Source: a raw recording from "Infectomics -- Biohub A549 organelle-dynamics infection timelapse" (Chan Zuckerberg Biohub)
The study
Live A549 human lung adenocarcinoma cells carrying fluorescent reporters are imaged in 3D over time on Mantis, a label-free and light-sheet microscope, in three conditions: uninfected, dengue virus (MOI 5) and Zika virus (MOI 5). Each condition has one well and 81 fields.

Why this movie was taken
It is one field of the uninfected control well, B2 (no virus or vehicle added), for comparison with the infected wells. It was not chosen for what it shows and may be uneventful. Left panel: fluorescence, green = CAAX-mScarlet (plasma membrane), magenta = H2B-IFP (nucleus). Right panel: label-free phase of the same field, one plane. There are 11 frames, 120 min apart, from 5 h to 25 h after the other wells were infected (taking the archive's 'hours post perturbation' as the first frame); 0.260 µm per pixel. Fluorescence is a projection that may not span the cells' whole depth, shown with gamma 0.7 and fixed contrast; the brightest parts can saturate. Bleaching, drift and focus are not corrected. Fields of one well can overlap, so they are not independent replicates.

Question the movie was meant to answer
How do the shape, arrangement, membranes and nuclei of uninfected cells behave over this period, as a baseline for the infected wells?

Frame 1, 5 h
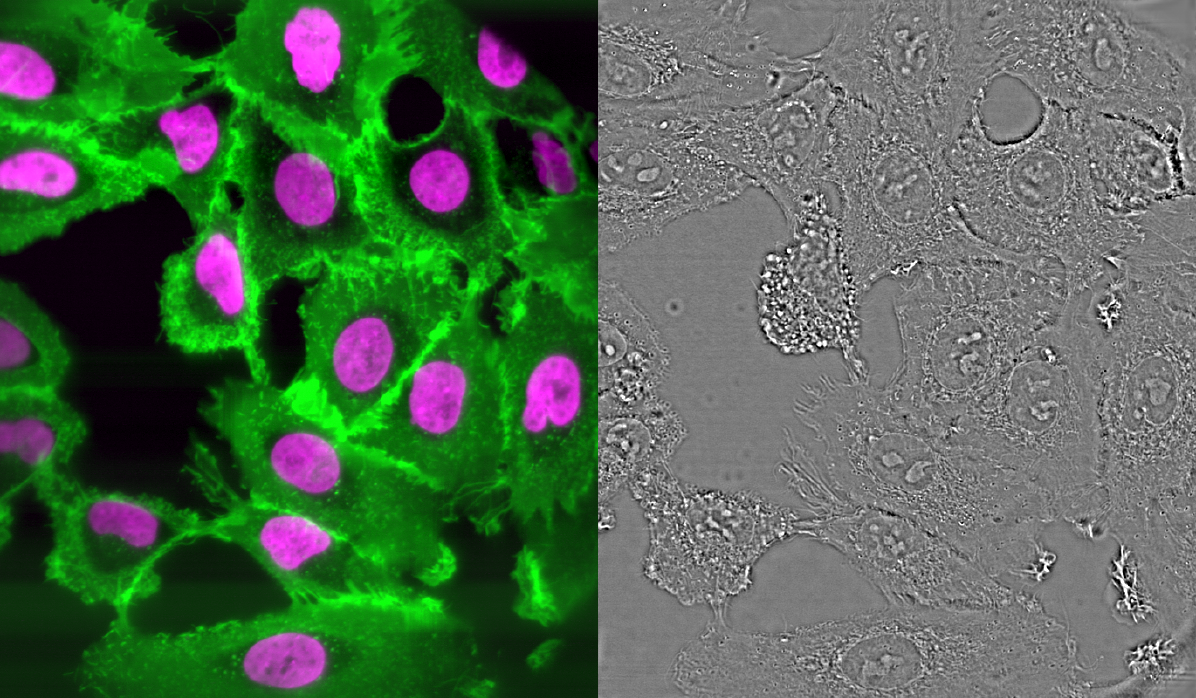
These A549 cells, a lung adenocarcinoma line of alveolar epithelial origin, form an incomplete sheet in which each cell balances adhesion to its neighbours against spreading and crawling over free substrate. CAAX-mScarlet, anchored by a lipid tail to the inner face of the plasma membrane, reports edges, protrusions and folds; H2B-IFP marks chromatin, so it would reveal mitosis or nuclear collapse. Phase adds nucleoli and cytoplasmic granules from unlabelled material. Without virus, the cells should show how much movement, division and death occurs anyway, the baseline for judging dengue and Zika effects.

At 5 h most cells are flat, well spread and in interphase: their chromatin is evenly textured, nucleoli are distinct, and none shows condensed mitotic chromosomes. CAAX signal is strongest where neighbours meet, probably because membranes overlap or ruffle there, and fine spikes at free edges are filopodia or retraction fibres. Several nuclei are lobed or indented, so irregular nuclei here do not require infection. One compact cell beside the largest gap differs, with dense granules and a membrane covered in short projections. Its nucleus is elongated but not fragmented, so it could be stressed, poorly attached or rounding; one frame cannot decide.

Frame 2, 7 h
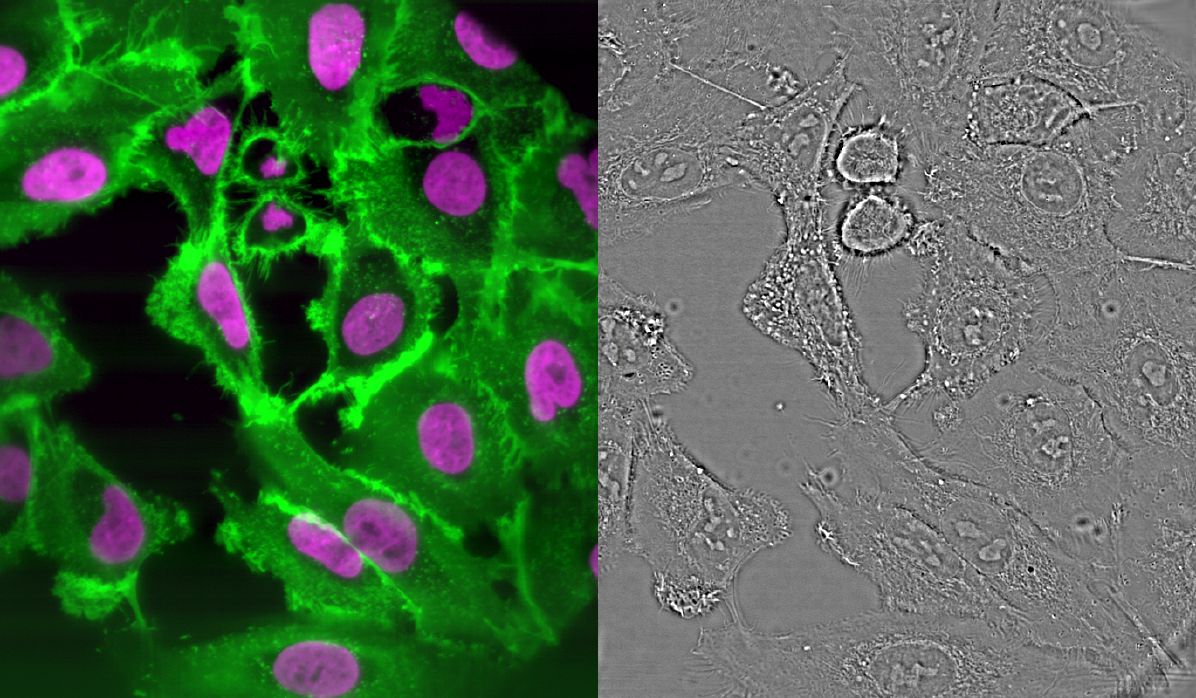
One cell has divided: two small, round daughters now sit side by side, each with a compact, irregular H2B mass and no visible nucleoli. Their chromatin is still condensed, which fits telophase and late cytokinesis. The mother was probably the flat interphase cell with the large oval nucleus that occupied this spot at 5 h, so it entered mitosis and separated its chromosomes within two hours. CAAX-labelled fibres still radiate from the daughters to their surroundings, probably retraction fibres left as the mother rounded up. Her withdrawal likely helped widen the gap below.

The granular cell has elongated and stays tethered to neighbours with its nucleus intact, which argues against death so far. Elsewhere, two lower cells have crawled until their nuclei lie side by side. A weakly CAAX-labelled cell with a crescent nucleus now occupies the round gap in the sheet; it is probably the similarly dim cell seen nearby at 5 h, which would mean roughly 30 µm of migration, but identity is uncertain at this sampling.

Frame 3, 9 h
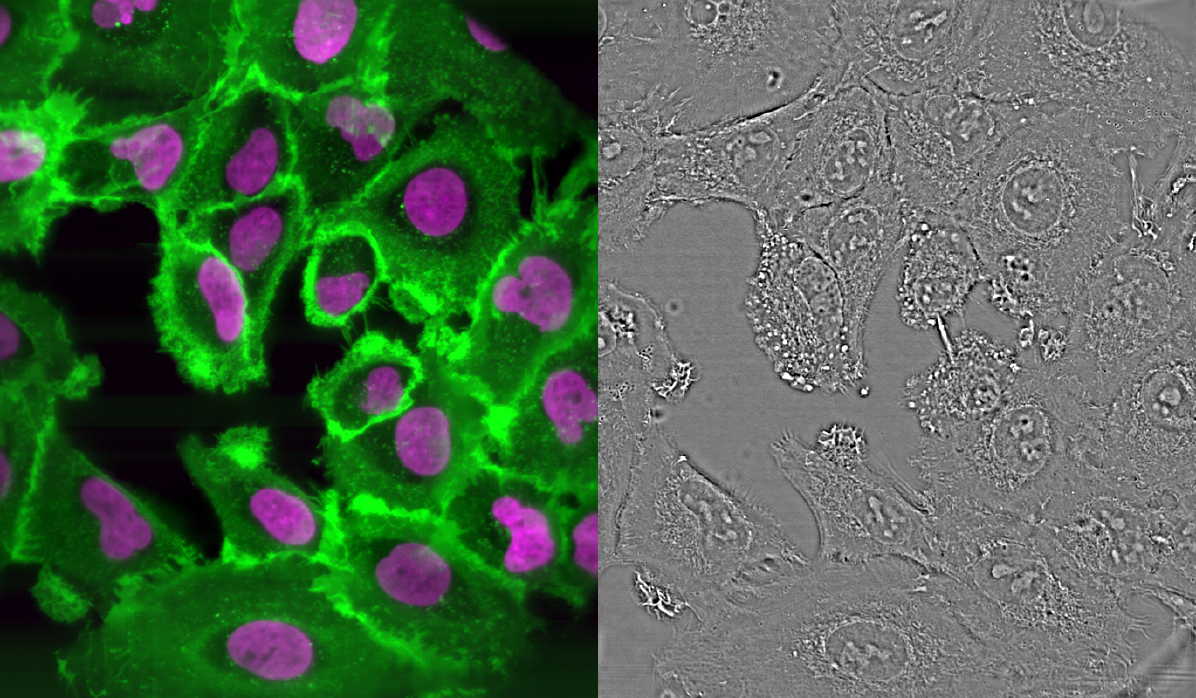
A second cell has divided, while the first pair of daughters has returned to interphase. The earlier daughters have probably become the two flat neighbouring cells at the former division site: their H2B is smooth and oval again, nucleoli are visible, and they have respread against each other and the granular cell. Decondensation, nucleolar reassembly and re-adhesion thus took under two hours.

Across the gap, the cell that was in interphase at 7 h is replaced by two small, compact cells with small nuclei. A thin, straight strand joins them in phase, probably the intercellular bridge awaiting abscission. Their strong CAAX rims fit membrane still folded before spreading.

The granular cell has lost its lower tether but keeps an intact nucleus and broad, ruffled edge, further weakening a death interpretation. Below it, the two cells with adjacent nuclei have probably moved apart, one now ruffling into the gap, so their contact was transient. Uninfected cells therefore still divide and rearrange readily.

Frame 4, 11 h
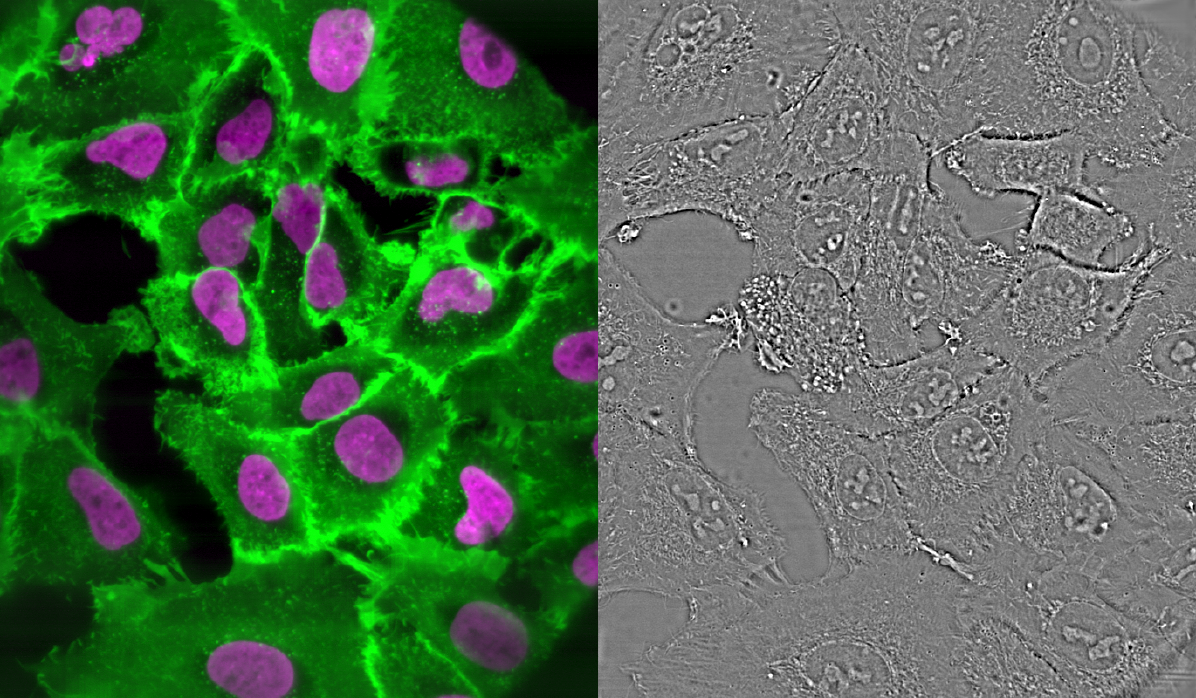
The sheet is closing its central gap as the second pair of daughters respreads, while a third division has probably opened a new space. The lower daughter has flattened across to the granular cell and its nucleus is oval again; the upper is probably the flat cell now pressed against another nucleus. Their bridge is no longer visible, consistent with abscission. The neighbour below has also broadened into the gap, so spreading and crawling together fill it.

Where the large, round-nucleated cell lay at 9 h, two compact cells with small nuclei now sit beside fresh bare substrate crossed by CAAX-labelled fibres. They are probably its daughters, already past chromosome condensation, though mitosis itself fell between frames.

The granular cell persists with an intact nucleus, now contacting neighbours on both sides of the former gap. At the upper edge, a spread cell has a lobed nucleus with small H2B bodies beside it, probably micronuclei; such defects therefore occur without virus.

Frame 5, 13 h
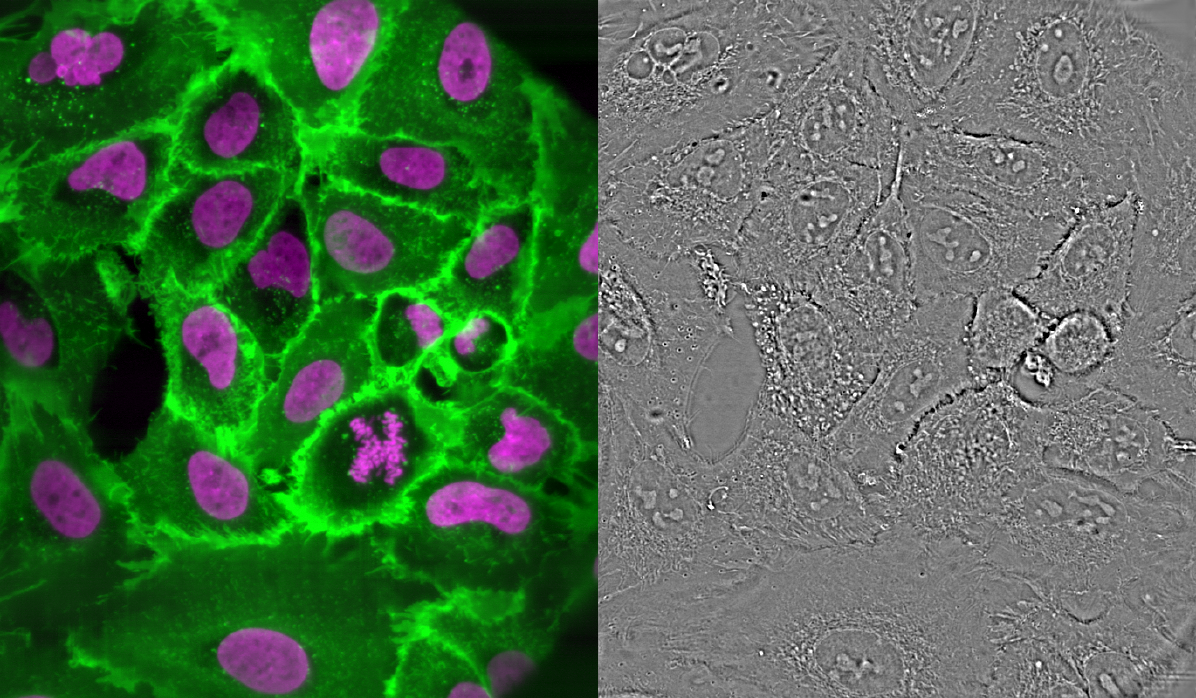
The sheet keeps dividing: one cell is in mitosis and another has probably just divided. The cell that had the large oval nucleus at 11 h has condensed its chromatin into individually visible chromosomes and lost its nucleoli. Its chromosomes form a four-armed cross rather than a single plate. This could be prometaphase, when kinetochores are still capturing microtubules, or a multipolar spindle, which would risk missegregation. The cell has not fully rounded up and remains broad within its CAAX-rich border.

Where the cell with the indented nucleus lay, two compact cells with small nuclei now touch, probably a fourth pair of daughters. The knot of membrane beside them could be blebs or shed material.

The third pair has probably respread with oval nuclei and nucleoli, supporting that division. Together with spreading neighbours, they have closed the upper gap. On the other side, the round gap has closed completely and the long gap below it has shortened from about 68 to 39 µm. The granular cell persists, its nucleus still intact.

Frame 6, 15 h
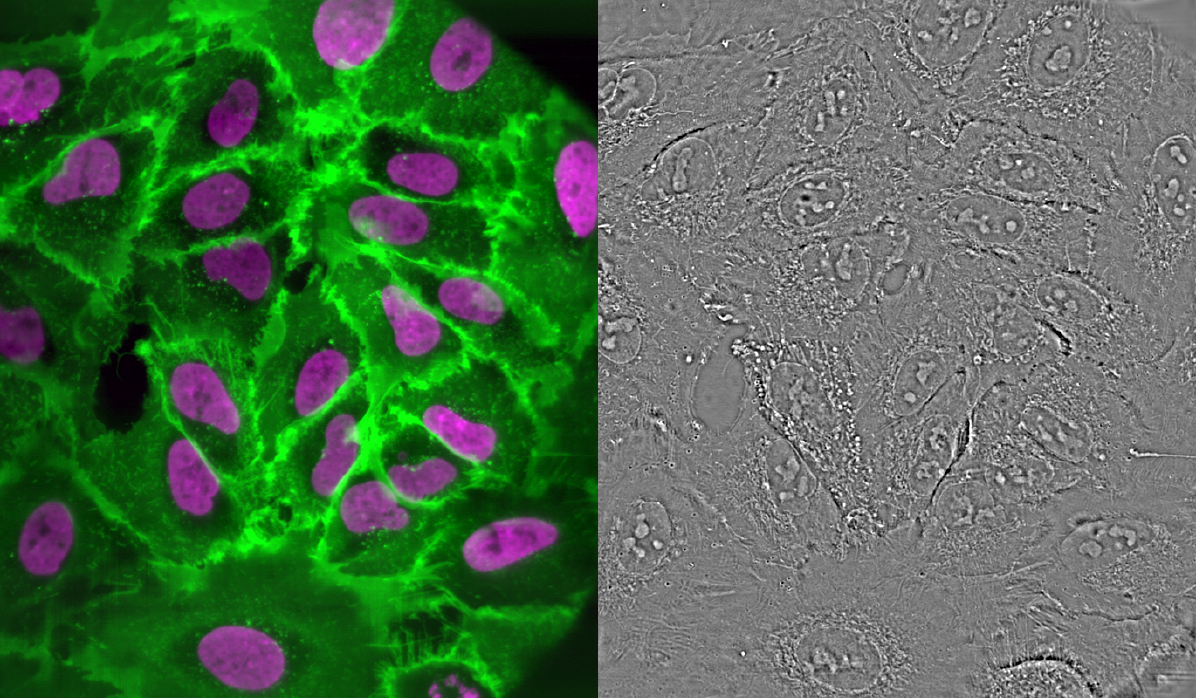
The mitotic cell has exited mitosis, and its progeny have probably already respread. Where the four-armed chromosomes lay, three flat cells with indented interphase nuclei and nucleoli now meet around a CAAX-rich junction. They could be three daughters of a multipolar division. However, this side of the sheet has gained only one nucleus since 13 h, which better fits two daughters joined by a neighbour that crawled in, unless a cell was lost unseen; identities remain uncertain at two-hour sampling. A faint, round H2B-positive body about 2.5 µm wide lies beside one of the three nuclei, probably a micronucleus left by a lagging chromosome. In colorectal cancer cells, multipolar prometaphases mostly become bipolar before anaphase and are thought to leave such laggards (PMC2719800). Division from visible chromosomes to re-formed nuclei took under two hours.

The compact fourth pair is gone, and at least one of the flat cells nearby is probably a respread member. The membrane knot and small gap beside it are no longer evident, so no lasting damage followed.

At the lower margin, another cell has rounded, with clumped H2B and CAAX-labelled fibres around it, probably early mitosis, though the field cuts it off. The remaining slit has shortened as neighbours spread, and the granular cell, narrower but with an intact nucleus, still shows no sign of death.

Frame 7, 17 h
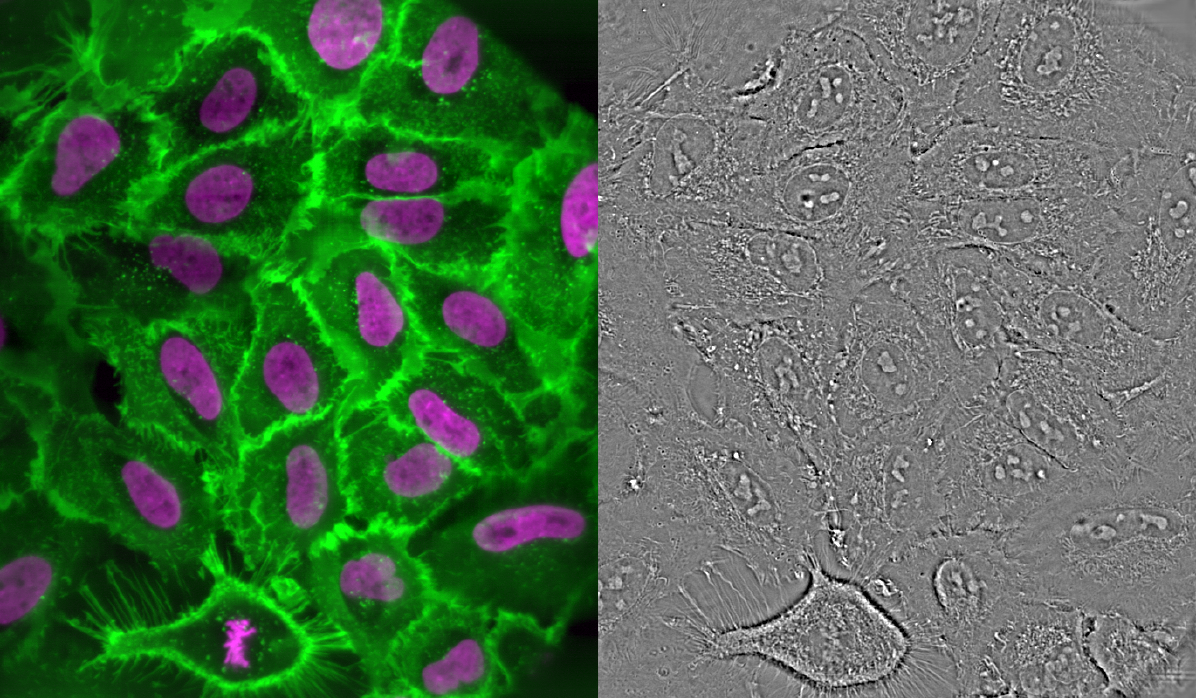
The large flat cell at the lower edge has entered mitosis. Its chromosomes, diffuse interphase chromatin at 15 h, now form one narrow, ragged plate, fitting late prometaphase or metaphase, and its nucleoli are gone. The plate lies across the cell's long axis, so the spindle probably runs along it, as is common in cells that stay elongated. Its body has withdrawn, leaving CAAX-labelled retraction fibres that probably mark retained adhesions and could guide respreading. Beside it, the cell suspected of early mitosis at 15 h is no longer seen rounded; the interphase nucleus now there may be a daughter's.

The three possible progeny of the four-armed mitosis have moved apart, each with its own CAAX border. One keeps a deeply notched nucleus, and the faint H2B-positive body now touches the nucleus of another. Both are compatible with faulty segregation, but lobed nuclei occur elsewhere here and a bipolar division with a lagging chromosome would leave the same body, so the multipolar question stays open.

The formerly granular cell has broadened, with fewer granules and an intact nucleus, so its compact state was probably reversible. The slit has narrowed further.

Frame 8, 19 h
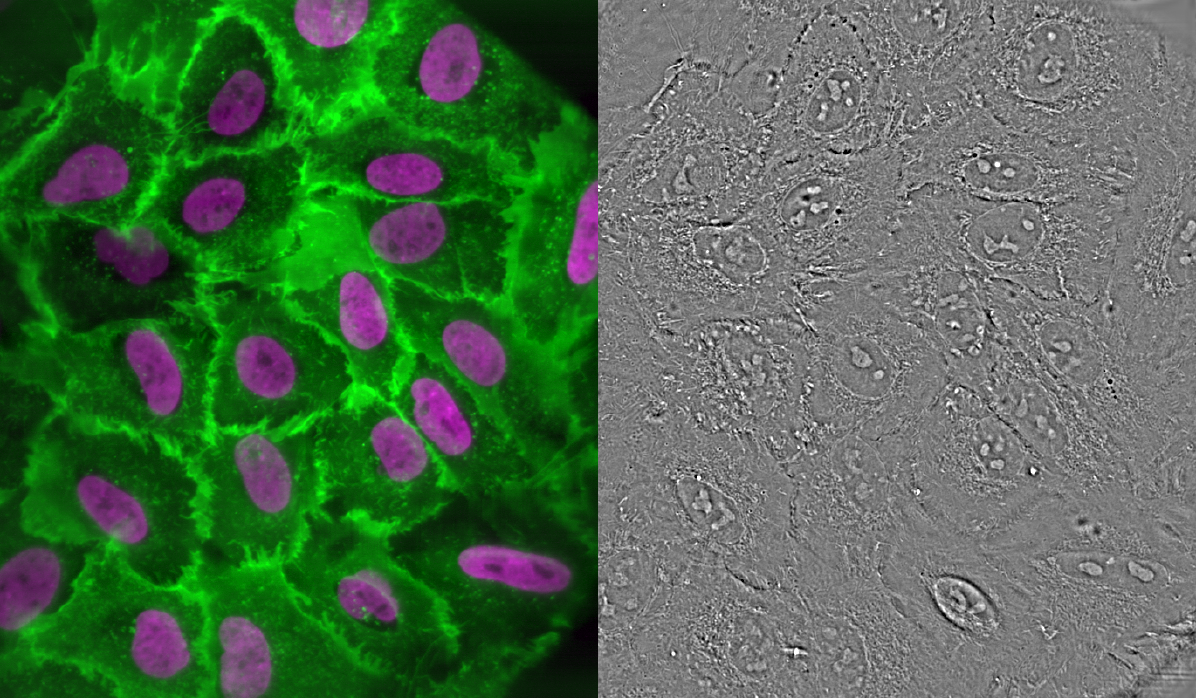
The sheet has become essentially continuous because the mitotic cell divided and its daughters respread while neighbours sealed the remaining slit. Where the chromosome plate lay at 17 h, two flat cells now sit side by side with oval, decondensed nuclei. They separated along the mother's long axis, supporting the predicted spindle orientation. A small refractile bar between their nuclei in phase is probably the midbody, so abscission may be unfinished even though spreading is well advanced. The long retraction fibres are gone, and the daughters' broad CAAX-labelled margins cover the ground they crossed, as expected if retained adhesions helped re-expansion.

Neighbours now meet along jagged CAAX-rich borders, probably interdigitating or overlapping ruffles. Beside the daughters, the cell with the lobed nucleus now has a narrower, creased one, sharply outlined in phase; its chromatin is not condensed or fragmented, so folding or compression is likelier than death. No mitotic chromosomes are visible, but 2 h sampling can miss divisions.

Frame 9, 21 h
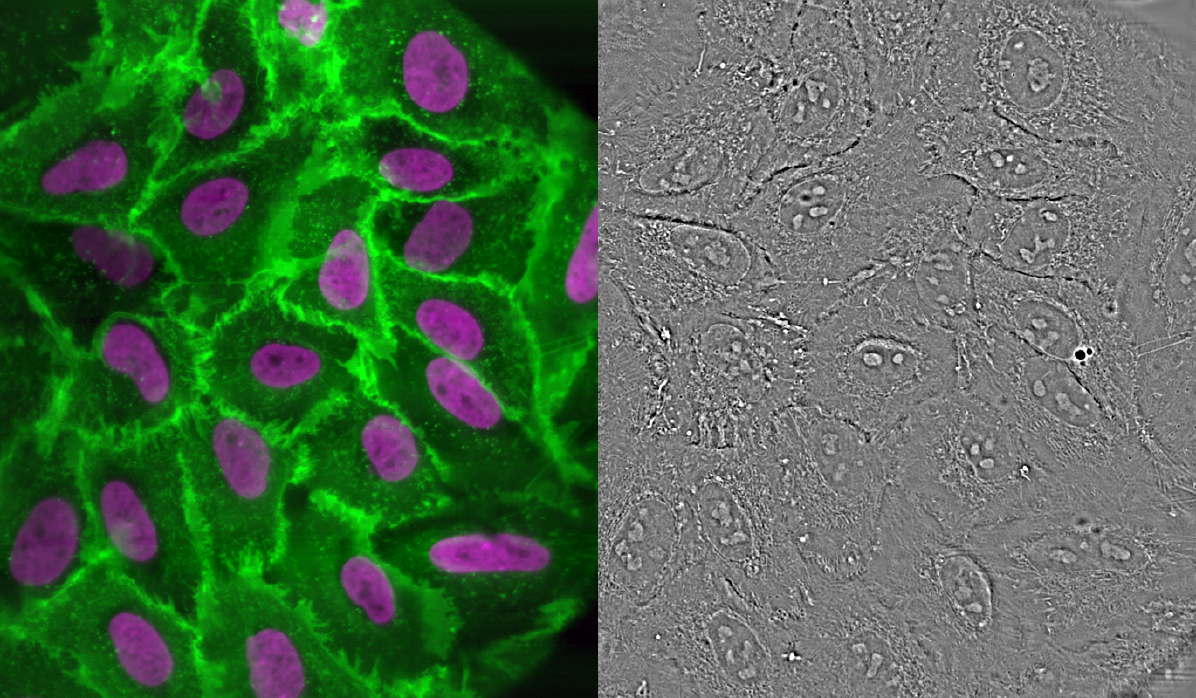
The closed sheet is now rearranging rather than filling space, with neighbours crawling under or over one another and redistributing their overlaps. Near the centre, the broad CAAX-rich patch, probably stacked lamellae, has become a narrow band as the adjacent nucleus moved toward it and a thin, punctate area of cell took its place. One neighbour's nucleus has changed from round to a flattened oval with intact nucleoli, consistent with shifting cytoskeletal forces or rotation.

The two recent daughters have moved further apart, yet a small refractile body persists between them, probably a midbody or its remnant; whether the bridge has been cut is unclear. Another thin strand, CAAX-labelled and carrying a small refractile bar, could be an older bridge or a membrane tether.

The creased nucleus is smooth and oval again, supporting reversible deformation over death. No definite mitosis is visible, although the nucleus cut by the upper edge looks mottled beneath bright membrane and cannot be staged.

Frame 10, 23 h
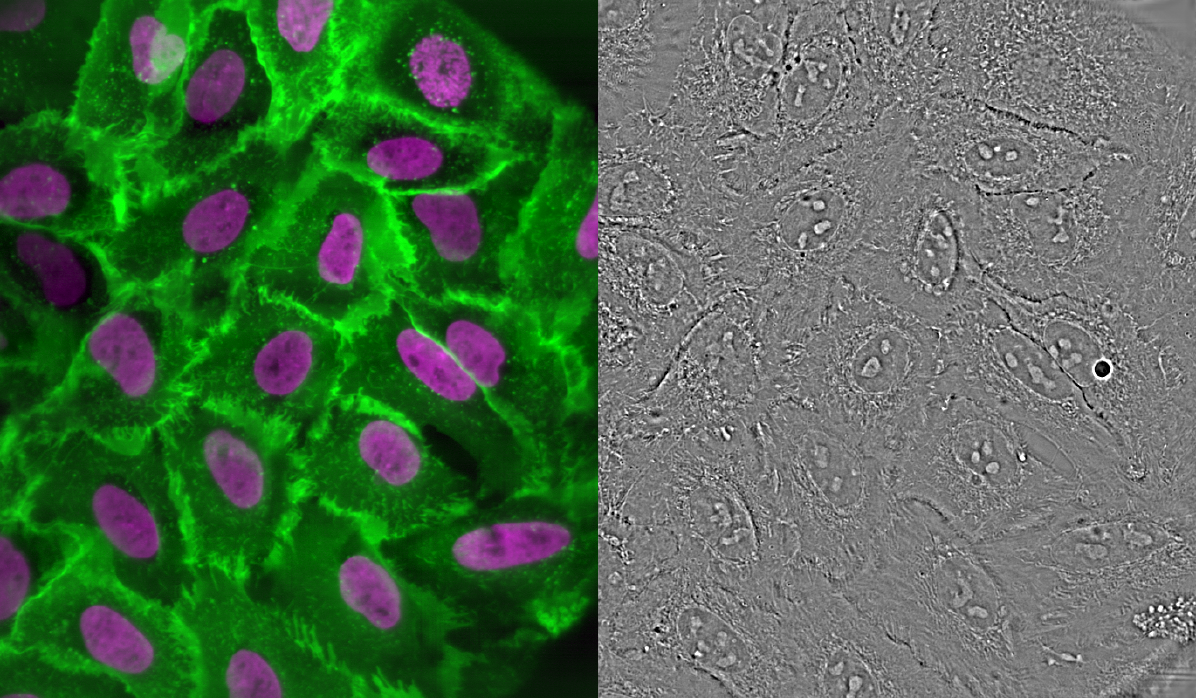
A cell near the upper right is probably entering mitosis. Its H2B, smooth at 21 h, is now coarsely mottled within a smaller, still rounded outline, and the nucleoli prominent in phase have disappeared. Condensing chromosomes and nucleolar disassembly fit late prophase. The cell remains spread, so full rounding has not occurred, and closure of the sheet has evidently not prevented mitotic entry.

Elsewhere the sheet keeps remodelling. The central flattened nucleus has become rounder, showing how readily interphase nuclei change shape, while two neighbours to its right have shifted from end to end to side by side across a sharp CAAX-rich border. A narrow gap has opened below them, so the cover is not permanently sealed.

The small body between the recent daughters is no longer evident, consistent with bridge severing and midbody loss, or a change of focus. The upper-edge nucleus now looks smooth, favouring overlying membrane at 21 h, although an unseen division is possible. A granular, refractile body at the lower right margin could be a dying cell or debris; fluorescence is too dim there to decide.

